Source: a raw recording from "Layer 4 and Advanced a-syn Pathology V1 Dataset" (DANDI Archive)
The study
Alpha-synuclein preformed fibrils, which seed Lewy-like aggregates as in Parkinson's disease and Lewy body dementia, were injected into mouse primary visual cortex (V1). Neuronal calcium was imaged there in vivo, in layer 4 at 3-6 months after injection and, in another mouse line, at a later stage.

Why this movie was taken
It is one of many recordings collected to follow V1 activity, not chosen for what it shows. It films live Scnn1a-Cre:GCaMP8s mouse 1459 at 4 months after injection; the file does not say whether it got fibrils or was a control. The run is labelled DG, read as drifting gratings; stimulus times are not stored. Two-photon GCaMP8s, mainly in layer 4 excitatory neurons, brightens when they fire and does not label aggregates. Left: fluorescence, fixed contrast. Right: dF/F of the same field against each pixel's 30th percentile in this clip, black 0% to white +62%; fine speckle is noise, embossed edges are motion. Raw rate 10 Hz; 4 raw frames averaged per movie frame (0.4 s), 150 frames, 0-59.6 s, cut from raw frames 767-1366 of 1500. Rigidly aligned and smoothed; brief events are blurred. Scale not recorded; orientation may be rotated or mirrored.

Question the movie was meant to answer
Which cells, if any, change in calcium signal during this run, when, and are changes isolated or shared across the field?

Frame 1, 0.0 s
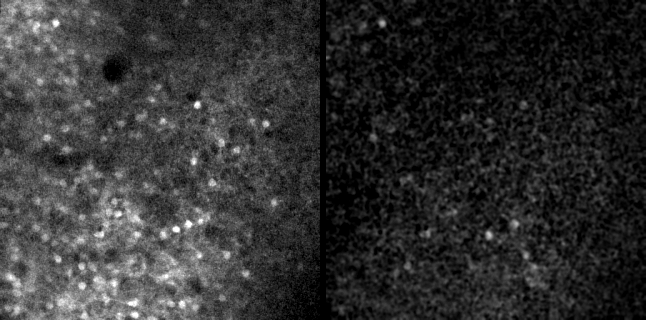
The network is mostly near rest, with only a scattered handful of layer 4 neurons carrying raised calcium. These cells are mainly excitatory neurons of V1's chief thalamic input layer. They receive visual drive from the lateral geniculate nucleus, excite one another locally, are held in check by inhibitory interneurons, and pass activity mainly to layer 2/3. When a neuron spikes, calcium enters through voltage-gated channels and binds GCaMP8s, so its soma brightens and then fades as calcium is cleared.

Many labelled somata lie in a haze of neuropil, and the round unlabelled gap is probably a blood vessel in cross-section. Resting brightness mixes expression level with baseline calcium, so bright is not the same as active. In the short row of bright somata, two cells stand above their own baseline in dF/F while the equally bright cell between them does not. One soma in the far upper corner is also elevated, as are a few fainter ones, with no field-wide rise.

The run probes whether activity, probably during drifting gratings, recruits individual cells or the population together. In other work, V1 neurons respond selectively to orientation and alpha-synuclein aggregates can disturb firing; this mouse's treatment is unknown, so neither can be assigned here.

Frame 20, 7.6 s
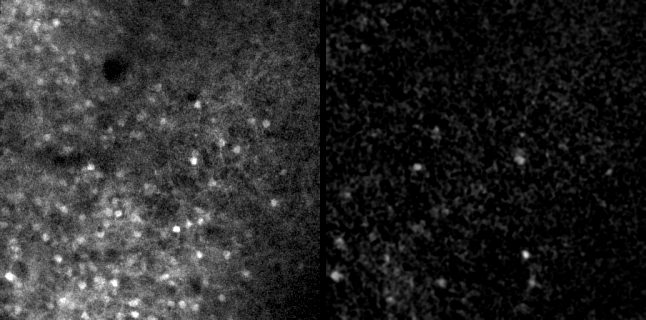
Layer 4 activity passes between individual neurons, each on its own schedule, rather than rising as one population event. Of the two row cells elevated at the start, one is back near baseline by about 1.6 s and the other only weakens, lingering until about 4 s. The bright cell between them stays bright with little dF/F, supporting high resting signal rather than a new response. A soma just below the row rises by 1.2 s and stays high through 7.6 s, with a weaker neighbour beneath it. GCaMP8s decays within about a second or less in other work, so this cell probably kept firing. The upper-corner cell dips briefly, is raised again by 1.6 s and fades by 6.4 s. Another neuron flares near 2.4 s and is down by 4.0 s, more like a short burst.

Around 6.0 s several neurons brighten within a few frames of one another: the row's far end cell, a mid-field cell above it and a few in the lower field. Two more near the elongated dark band follow by 6.4 s, one only briefly. Shared input could favour this overlap, but the onsets are not simultaneous.

The haze rises and falls repeatedly from 3.2 s and clears by 7.6 s. This could be shared neuropil input, but the image also shifts at 5.2 and 6.0 s, so brain motion is at least as likely. Differing input, tuning or spontaneous firing could each explain the staggered timing.

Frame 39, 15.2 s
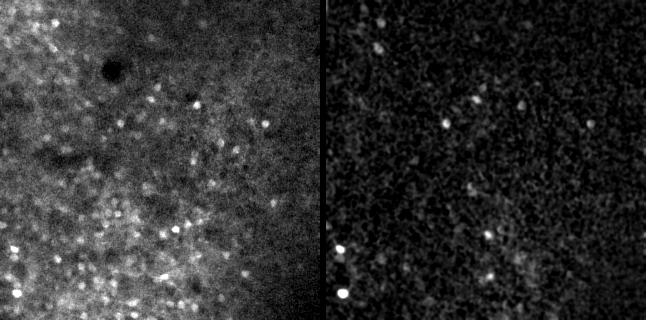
Layer 4 falls nearly silent and then recruits a largely different, still sparse set of neurons. The mid-field cells active earlier are near baseline by 8.8 s, and at 10.0 s few somata stand out while the neuropil dims too. That dip could be a shared fall in input, though a slight focus shift could do the same. It exaggerates the quiet, because two neurons near the lower edge still stand about 30% above their surroundings.

Those two, weakly raised since about 8 s, become the strongest signals in the field. One steps up at 10.8 s and the other climbs more gradually until about 13 s; both stay strong through 15.2 s. More than four seconds outlasts the sensor's decay, so both probably fire repeatedly. A third cell peaks at 11.2 s, then weakens but stays above baseline. A neuron below the vessel flares by 12.8 s, dips and returns by 15.2 s, when others join, including upper-corner cells and a neighbour of the bright row.

These loosely overlapping onsets could reflect a new grating favouring another tuned subset, or arousal raising excitability; without stimulus times neither can be tested.

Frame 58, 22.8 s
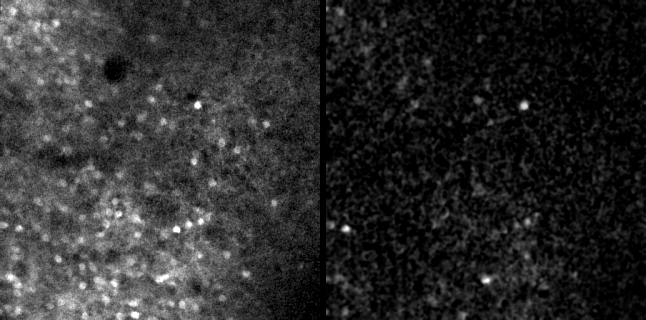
Layer 4 is handing activity on again: the group active at 15.2 s winds down and a few other neurons take over singly. The two lower-edge cells hold until about 17.6 s and then part. One falls by a third within a frame and is weak by 19.2 s, while the other declines over some 3 s and is still slightly raised at 22.0 s. That is slower than GCaMP8s clearance in other work, so firing probably tapers, above all in the second cell. Most of their companions, including the cell below the vessel, drop out by 17.6 s.

A mid-field neuron flares only around 16.4 s, and an upper-corner cell is briefly raised again at 19.2 s. The bright soma beside the small dark gap is raised from 16.8 to 20.4 s, weak at 21.6 s and strong again by 22.4 s, suggesting a lull between bouts of firing. Just above the fading pair, another neuron starts by 20.4 s, is strong by 21.2 s and persists. A lower-field cell joins at 22.8 s, probably the one that peaked at 11.2 s.

The neuropil flickers, brighter at 19.2 s than before or after, but focus shifts could cause this. Changing drive, adaptation or local inhibition could each explain the turnover.

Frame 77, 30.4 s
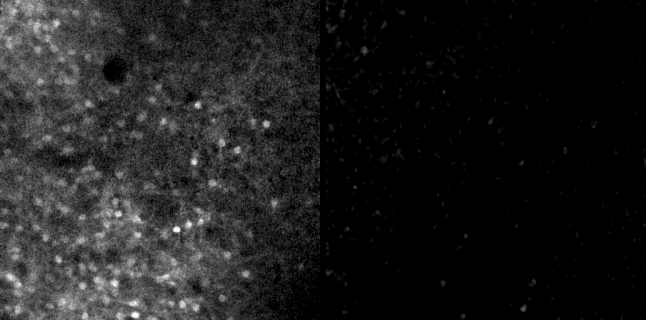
Layer 4 winds down to near silence, broken by a few brief bouts in single neurons. The cell beside the small dark gap and the lower-field cell are strongly raised at 22.8 s, but weak by 24.0 s and near baseline by 25.2 s. That fits firing that nearly stopped followed by sensor clearance, unlike the slower taper of the stronger lower-edge cell.

The neuron just above the lower-edge pair persists to 24.4 s, sinks to its low by 26.0 s, fires again from 26.8 to 28.4 s and is down by 29.2 s. A mid-field neuron rises modestly near 24.4 and 28.4 s, with a dip between. Sharing a second bout could mean common input, but their onsets differ by more than a second, so the evidence is weak. An upper-edge cell is raised at 25.2 s, when most others are quiet.

By 30.4 s only faint somatic signals remain. Neuropil dims broadly at 25.2 and 30.4 s and brightens near 27.6 s, probably shared input or focus shift. Gaps between stimuli, adaptation or lower arousal could explain the quiet.

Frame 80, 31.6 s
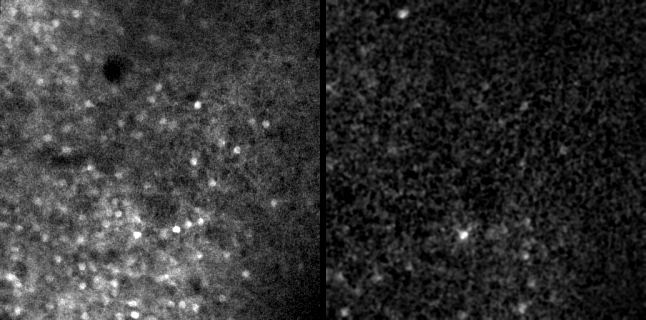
Layer 4 leaves its near-silence through a few individual neurons rather than a population burst. A soma beside the bright row, on the side nearer the densely labelled tissue, is faintly raised at 30.8 s, strong by 31.2 s and still strong at 31.6 s. A rise this fast fits a burst of spikes driving calcium entry. Short extensions around it could be proximal dendrites filling with calcium as spikes spread back into them, though neighbouring neuropil could look similar.

An upper-edge neuron rises more gradually, faint at 30.8 s and clear by 31.6 s. A bright cell farther across the field does the opposite: already raised at 30.8 s, it fades by 31.6 s, so the bouts overlap without sharing a time course.

The haze recovers across the whole field within 0.4 s, even where few cells are labelled. With the slight image shift, this favours focus or motion over shared input for the 30.4 s dip, so that frame probably overstated the silence.

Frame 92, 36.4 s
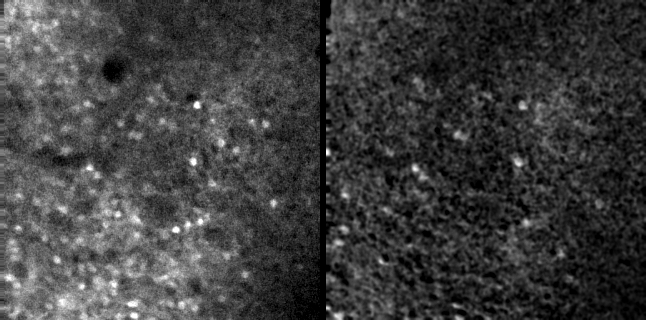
Layer 4 passes from a few brief bouts to a somewhat larger, still sparse active set. The soma beside the bright row falls steadily after 31.6 s and is weak by 32.4 s, as a short burst followed by sensor clearance would. The upper-edge neuron fades more gradually, until about 34.8 s.

Two neighbours near the field's edge then take turns: one starts by 32.4 s, peaks at 33.2 s and fades by 34.8 s, while the other is raised from 33.6 s and strong by 35.6 s. Differing tuning or unequal inhibition could stagger them despite shared local input. The cell beside the small dark gap builds from 33.2 to 34.8 s and weakens by 36.4 s, probably as repeated spiking adds calcium faster than it is cleared. The row's end cell is raised from about 34.0 to 35.6 s.

Two adjacent mid-field neurons overlap only briefly: one has been weakly raised since 34.0 s, the other joins at 35.6 s, and by 36.4 s the newcomer is already about half its peak. Common input or coupling could link them, but they neither start nor end together. Motion accompanies the haze brightening by 36.4 s, so faint new signals then remain uncertain.

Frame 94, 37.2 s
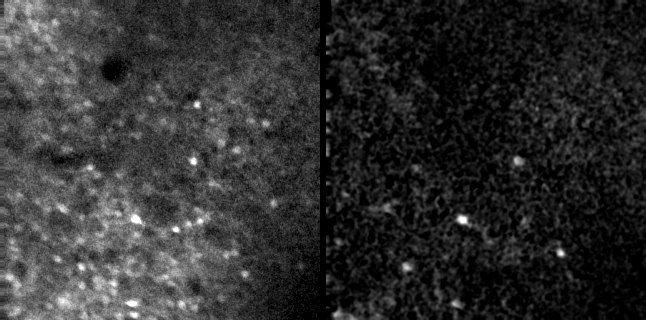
Layer 4 turns over again: one neuron fires a strong new bout while several others fall back. A soma beside the bright row, a close neighbour of the one that burst near 31 s rather than the same cell, is near baseline at 36.4 s, strong at 36.8 s and stronger at 37.2 s. Its neighbour stays quiet, so closeness alone does not make two layer 4 cells fire together. The continued rise suggests several spikes adding calcium faster than the cell clears it. A faint extension beside it could be a filling dendrite. Two well-separated lower-field neurons also become clear by 37.2 s, both still weak at 36.8 s, so a shared drive is possible but their onsets only roughly coincide.

The cell beside the small dark gap drops towards baseline. Of the two adjacent cells raised together at 36.4 s, one returns to near baseline and the other only dips, while another mid-field neuron stays elevated throughout.

The neuropil dims across the field as the motion pattern clears, so many faint signals at 36.4 s were probably motion or focus, and falling neuropil input need not be invoked.

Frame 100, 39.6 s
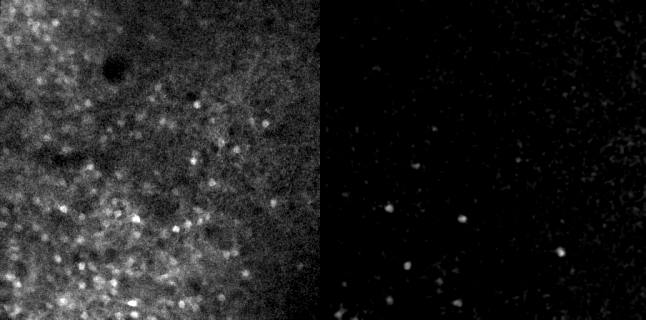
Layer 4 now holds a small set of neurons active together for about 2 s, with members joining and leaving on separate schedules. The soma beside the bright row stays strong through 38.8 s, probably sustained by repeated spiking, whereas its close neighbour's burst near 31 s lasted only about a second. Farther into the densely labelled tissue, another neuron builds from faint at 37.2 s to a peak near 38.8 s. Above it, the mid-field cell that had only dipped at 37.2 s flares at 38.4 s and weakens by 39.2 s without reaching baseline. One lower-field neuron eases from its 37.6 s peak but holds; the other dips slightly at 37.6-38.0 s, then reaches its maximum at 38.8 s, suggesting renewed firing. A second mid-field cell drops out by 38.4 s. Overlapping activity with unequal timing fits partly shared drive filtered by each cell's tuning and inhibition, perhaps one grating.

From 38.8 s the neuropil dims across the field. Reduced shared input or a focus change could cause this, and it exaggerates the simultaneous somatic decline at 39.6 s: relative to their surroundings, several somata hold most of their signal, so local activity has not ended.

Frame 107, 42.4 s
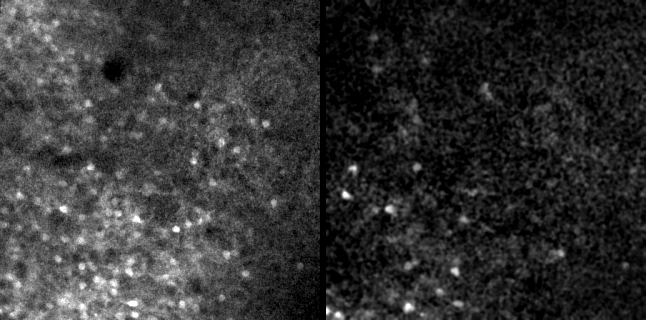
Layer 4 shifts its activity from the earlier group toward neurons in the more densely labelled tissue. The soma beside the bright row recovers at 40.0 s along with the haze, supporting the view that dimming exaggerated its drop at 39.6 s. It stays strong to 40.8 s, then weakens by 41.6 s, so its long bout is probably tapering. The outlying lower-field neuron fades from 40.0 s.

A soma at the densely labelled margin, near baseline at 40.8 s, is strong by 41.6 s and stays so, while its neighbour lags, faint at 41.6 s and strong at 42.4 s. They could share input yet reach firing threshold at different times. The neuron that peaked near 38.8 s strengthens again, suggesting renewed spiking, and a lower-field cell builds from 40.4 s.

Thin processes flanking somata at 42.0 s could be dendrites filling with calcium, but they are gone by 42.4 s. The haze rises at 42.0-42.4 s; shared neuropil input or focus could explain it, but the strong somatic onsets came first.

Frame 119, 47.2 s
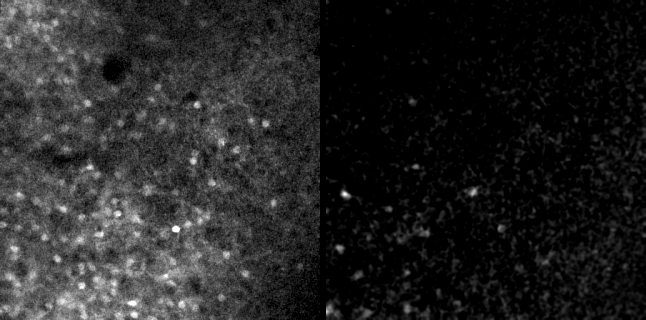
Layer 4 first swells a little further, to one of its busier moments at 42.8-43.6 s, then winds down to two well-separated neurons as its clearest signals. The two neighbours near the field's edge, strong at 42.4 s, now part: one falls to about half by 44.0 s and goes on fading, while the other dips slightly, recovers by 44.8 s and stays strong. After about 6 s, its signal far outlasts sensor decay, so it is probably still spiking. A cell just inward of them stays high to about 45 s and then tapers to faint, while the strong lower-field cell, which peaks at 42.8 s, is near baseline by 44.8 s. Such unequal endings suggest that each cell's own tuning, adaptation or inhibition shapes its bout.

A neuron between the vessel and the small dark gap flares at 43.2 s and is nearly gone by 44.8 s, like a short burst. A mid-field cell holds a weak, elongated signal, possibly a dendrite or motion, before its soma becomes clear at 46.4 s.

The haze drops from 44.4 s and again at 47.2 s, perhaps through focus or reduced shared input, probably exaggerating the quiet.

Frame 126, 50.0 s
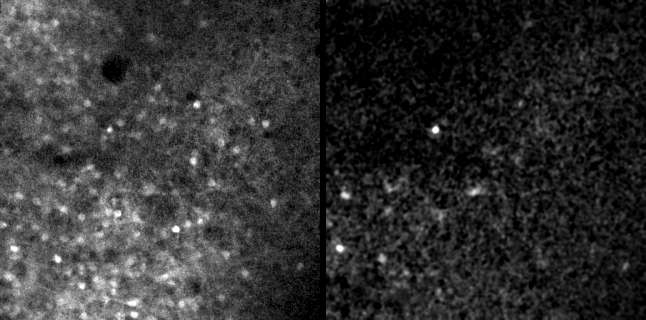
Layer 4 sinks to a low at 48.4-48.8 s, then several separate neurons fire within about 0.4 s of one another. A soma between the vessel and the elongated dark band goes from baseline at 48.8 s to strong at 49.2 s, staying so through 50.0 s; the same cell flared briefly near 6.8 s. It is almost invisible at rest, so low baseline brightness does not mean a cell cannot respond. Another soma near the densely labelled edge brightens sharply at the same moment. It is one of the lower-edge pair that fired from about 11 to 18 s and had been weakly active again since about 45 s. A cell below it builds more gradually to 49.6 s. This timing fits shared drive, perhaps a new grating, but chance overlap remains possible.

The long-active edge neuron weakens slightly but never reaches baseline, probably spiking repeatedly for about 9 s. The mid-field cell renews its firing at 49.2 s with a one-sided process; because other somata stay compact, a filling dendrite now seems likelier than motion. The haze also rises at 49.2 s, but too little to explain the strong somatic onsets.

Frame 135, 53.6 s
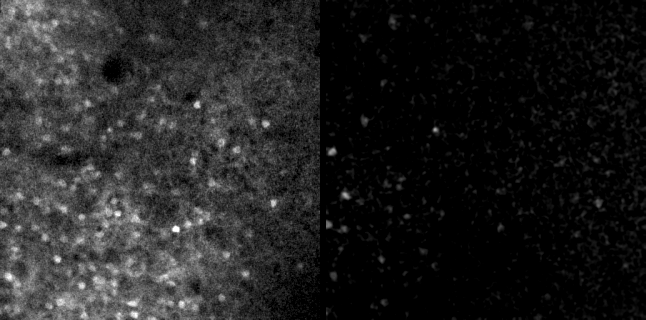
Layer 4 lets the group that fired together near 49.2 s disband cell by cell, while a few others take over. The soma between the vessel and the elongated dark band stays strong to 51.2 s, then drops to about half its peak by 52.0 s and holds near a third to half of it through 53.6 s, probably through reduced rather than ended firing. The mid-field neuron fades to near baseline by 52.8 s and its side process shortens with it, as a dendrite's calcium signal would. Their similar onsets but unequal endings fit shared drive shaped by each cell's own adaptation or inhibition.

Of the two strong neurons near the field's edge, the lower weakens from 51.6 s and is faint by 52.8 s, while the upper persists, now raised for about 12 s. A third, just above the fading cell, switches on between 52.0 and 52.4 s, peaks near 52.8 s and is weak by 53.6 s. An outlying neuron also brightens at 52.8 s.

The haze drops steeply across the field at 53.6 s, through focus change or reduced shared input, exaggerating the quiet. A neuron beside the dark band nevertheless remains raised, so its activity is probably real.

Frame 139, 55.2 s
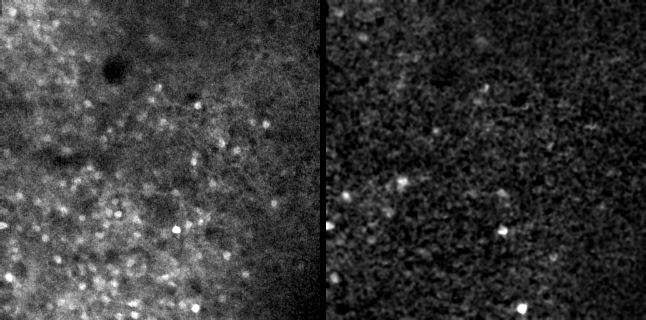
Layer 4 comes out of its low with several separated neurons firing, each on its own ramp. The brightest soma, at the end of the bright row, climbs from faint at 54.0 s to strong at 55.2 s. A lower-edge neuron, not one of the pair active earlier, climbs faster, faint at 54.4 s and very strong by 55.2 s, as continued spiking would produce. A neuron at the field's edge jumps by 54.4 s and stays high. Its neighbour below the elongated dark band, the long-active edge neuron, stays raised throughout and has now been active for about 14 s.

Others are briefer or fading: the soma between the vessel and the dark band rebounds slightly at 54.4 s and then declines, and one above the bright row peaks at 54.8 s and weakens. Another soma below the dark band emerges from a diffuse patch, perhaps its own dendrites or local neuropil, and becomes strong by 55.2 s.

Several somata rose while the haze was still low, so somatic firing and haze can separate. The field-wide haze rise at 55.2 s could be shared neuropil input, but the image shift with it makes motion or focus likely.

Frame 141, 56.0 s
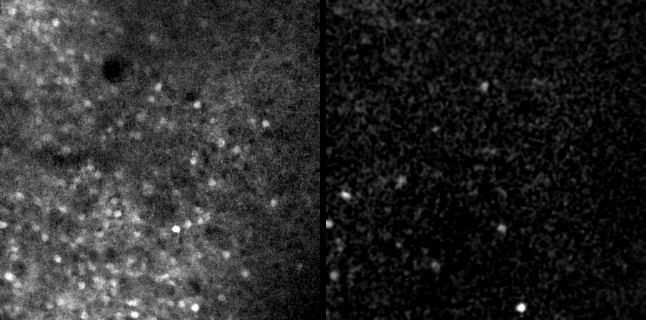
Layer 4 begins to lose its newest group cell by cell, and the losses are unequal enough to show that each neuron is shaping its own bout. The soma that emerged from the diffuse patch below the elongated dark band is strong at 55.6 s and weaker at 56.0 s. Against its surroundings it keeps about two thirds of its signal, so its firing has eased rather than clearly stopped. At 55.6 s it carries a thin one-sided process, possibly a dendrite filled by the same spikes, though motion could stretch it. The bright row's end cell declines from its 55.2 s peak.

The lower-edge neuron, by contrast, stays very strong, and the long-active edge neuron below the dark band persists, so both are probably still spiking. A soma near the small dark gap becomes clearer by 56.0 s, when a faint lower-field cell also appears.

The haze falls across the field at 56.0 s, through focus or reduced shared input, which exaggerates the fading but cannot explain why some somata hold firm and another strengthens.

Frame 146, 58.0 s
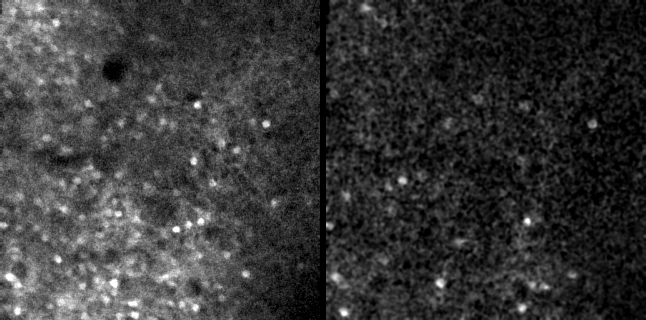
Layer 4 hands activity over once more, as fading cells give way to several separated neurons starting within about 0.8 s. The very strong lower-edge neuron eases from 56.8 s but stays raised to 58.0 s, fitting reduced rather than ended firing. The long-active edge neuron below the elongated dark band weakens by 57.2 s, closing a bout of about 16 s, and the cell near the small dark gap is already near baseline at 56.8 s.

In the bright row, activity swaps ends: one end cell fades by 57.2 s while the opposite one goes from faint to strong by 57.6 s. The soma in the diffuse patch strengthens again, peaking at 57.6 s. A lower-field neuron beside a fading one and an outlying cell also start at 57.2 s. Shared drive, perhaps a new grating, could explain these clustered onsets; chance remains possible.

The haze recovers by 58.0 s, first in the densely labelled tissue, through neuropil input or focus. The faintest late signals remain uncertain, but the strong, compact somata exceed that rise.

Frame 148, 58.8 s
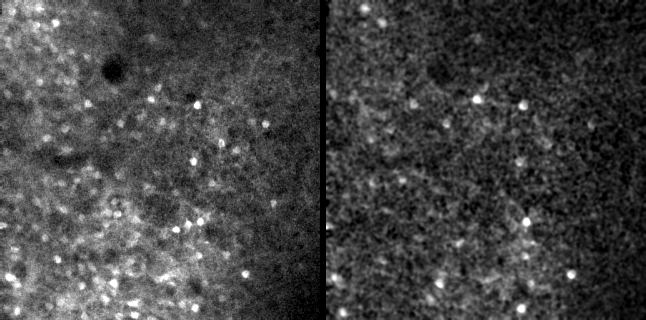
Layer 4 recruits another scattered set of neurons faster than the previous group withdraws, so by 58.8 s it holds one of its widest active sets of the clip so far, still without a population burst. A soma between the vessel and the small dark gap goes from faint to strong by 58.4 s, together with the cell beside that gap, and both hold at 58.8 s, so they may share drive. A mid-field neuron and one just below the bright row also jump at 58.4 s but weaken by 58.8 s, more like short bursts. An outlying lower-field cell joins only at 58.8 s, as two upper-corner cells strengthen.

Meanwhile, the soma in the diffuse patch and the outlying cell on the sparsely labelled side fade. The row's end cell dips at 58.4 s and returns strong, possibly a pause in firing, though somata look stretched then, so motion may cause the dip. A faint line leading to it at 58.8 s could be a dendrite.

The haze rises to its highest level, mainly in densely labelled tissue, through neuropil input or focus, leaving the faintest signals uncertain.

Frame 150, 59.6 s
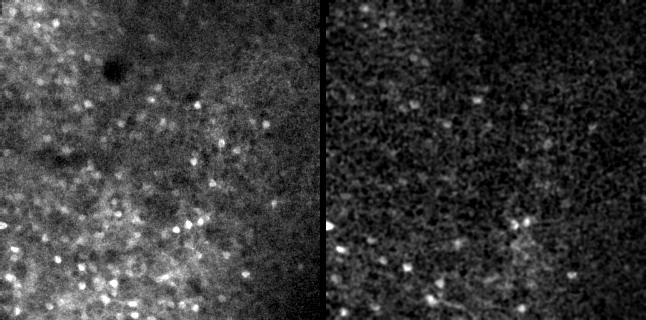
Layer 4 ends the clip with another handover, as a cluster of neurons in the densely labelled tissue fires while the scattered group of 58.8 s withdraws. Four somata near the field's edge and below are clearly raised by 59.2 s and strong at 59.6 s, so they may share drive. They strengthen while the haze falls, which makes real firing likelier than focus. A thin process leaving the lowest could be a dendrite filling with calcium, though motion could mimic it.

The cell beside the small dark gap drops within 0.4 s, while its partner nearer the vessel holds to 59.2 s and then weakens, so any drive they shared did not end their bouts together. The outlying and lower-edge cells also fade, partly exaggerated by the dimming.

The bright row's middle neuron is now raised beside its weakening end neighbour. Its bright baseline evidently does not prevent a response. Across this clip, activity remains sparse and shared only among small, changing subsets; without stimulus times, its cause stays open.

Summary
Layer 4 excitatory neurons receive thalamic input, excite one another and are restrained by inhibition. Spiking lets calcium in, and GCaMP8s reports it. Over 59.6 s the network passed activity among small, changing sets of neurons and never fired as a whole: at most about 15 cells, of several hundred visible somata, were clearly raised at once.

A few cells were raised at 0.0 s, and one below the bright row stayed so from 1.2 to past 7.6 s. Activity was low near 10 s, then two lower-edge cells, weakly raised since 8 s, fired strongly from about 11 to 18 s before tapering. Activity sank again by 30.4 s, though a field-wide dimming exaggerated that silence. Single bouts resumed at 31.2 s, and a larger set was active from 37 s, widest at 42.8-43.6 s. After a low at 48.8 s, several separated cells rose at 49.2 s. Overlapping groups followed from 54.8 s, and the active set was again among its widest at 58.8-59.6 s.

Many bouts lasted a second or two, while one edge neuron stayed raised from about 41 to 57 s. Adaptation, inhibition or changing drive could each produce this turnover.

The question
The movie answers this partly. Many individual cells clearly change: a lower-edge pair (11-18 s), a different lower-edge neuron (55.2 s), edge neurons (from 41 s), a soma between the vessel and the dark band (49.2 s), and densely labelled tissue cells (59.6 s). Changes are mostly isolated or overlap in small subsets with unequal endings. No onset cluster exceeds about seven cells within 0.4 s, which independent timing could often produce; onsets clump slightly more than chance overall, so weak shared drive remains possible. No population burst appears.

Field-wide haze changes, as at 30.4 s, are shared but cannot be separated from focus or motion. Changes of similar size occur in this mouse's spontaneous run a month earlier, so they need not follow gratings. Without stimulus times, gratings cannot be linked to any onset, and without treatment status nothing can be attributed to fibrils.

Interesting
1. Bout length varies widely, from about a second to some 16 s in one edge neuron, with several others near 10 s. This could reflect differences in tuning, adaptation or inhibition. I am fairly sure of the variation, but not of its cause. Aligning spike-inferred traces to grating times over repeated trials would test it.

2. Resting brightness predicts responses poorly. A nearly invisible soma gave the field's strongest relative rise at 49.2 s. The brightest row cell, with little dF/F at 0.0 s, was raised at 55.2 s. Expression level may dominate baseline. I am moderately sure; a co-expressed static fluorophore would test this.

3. Close neighbours can fire apart. Two somata beside the bright row, near each other, burst separately near 31 s and from 36.8 s, each quiet during the other's bout. Differing thalamic input or tuning could separate them. I am sure of the timing, not of the cause; mapping both cells' orientation tuning would test it.

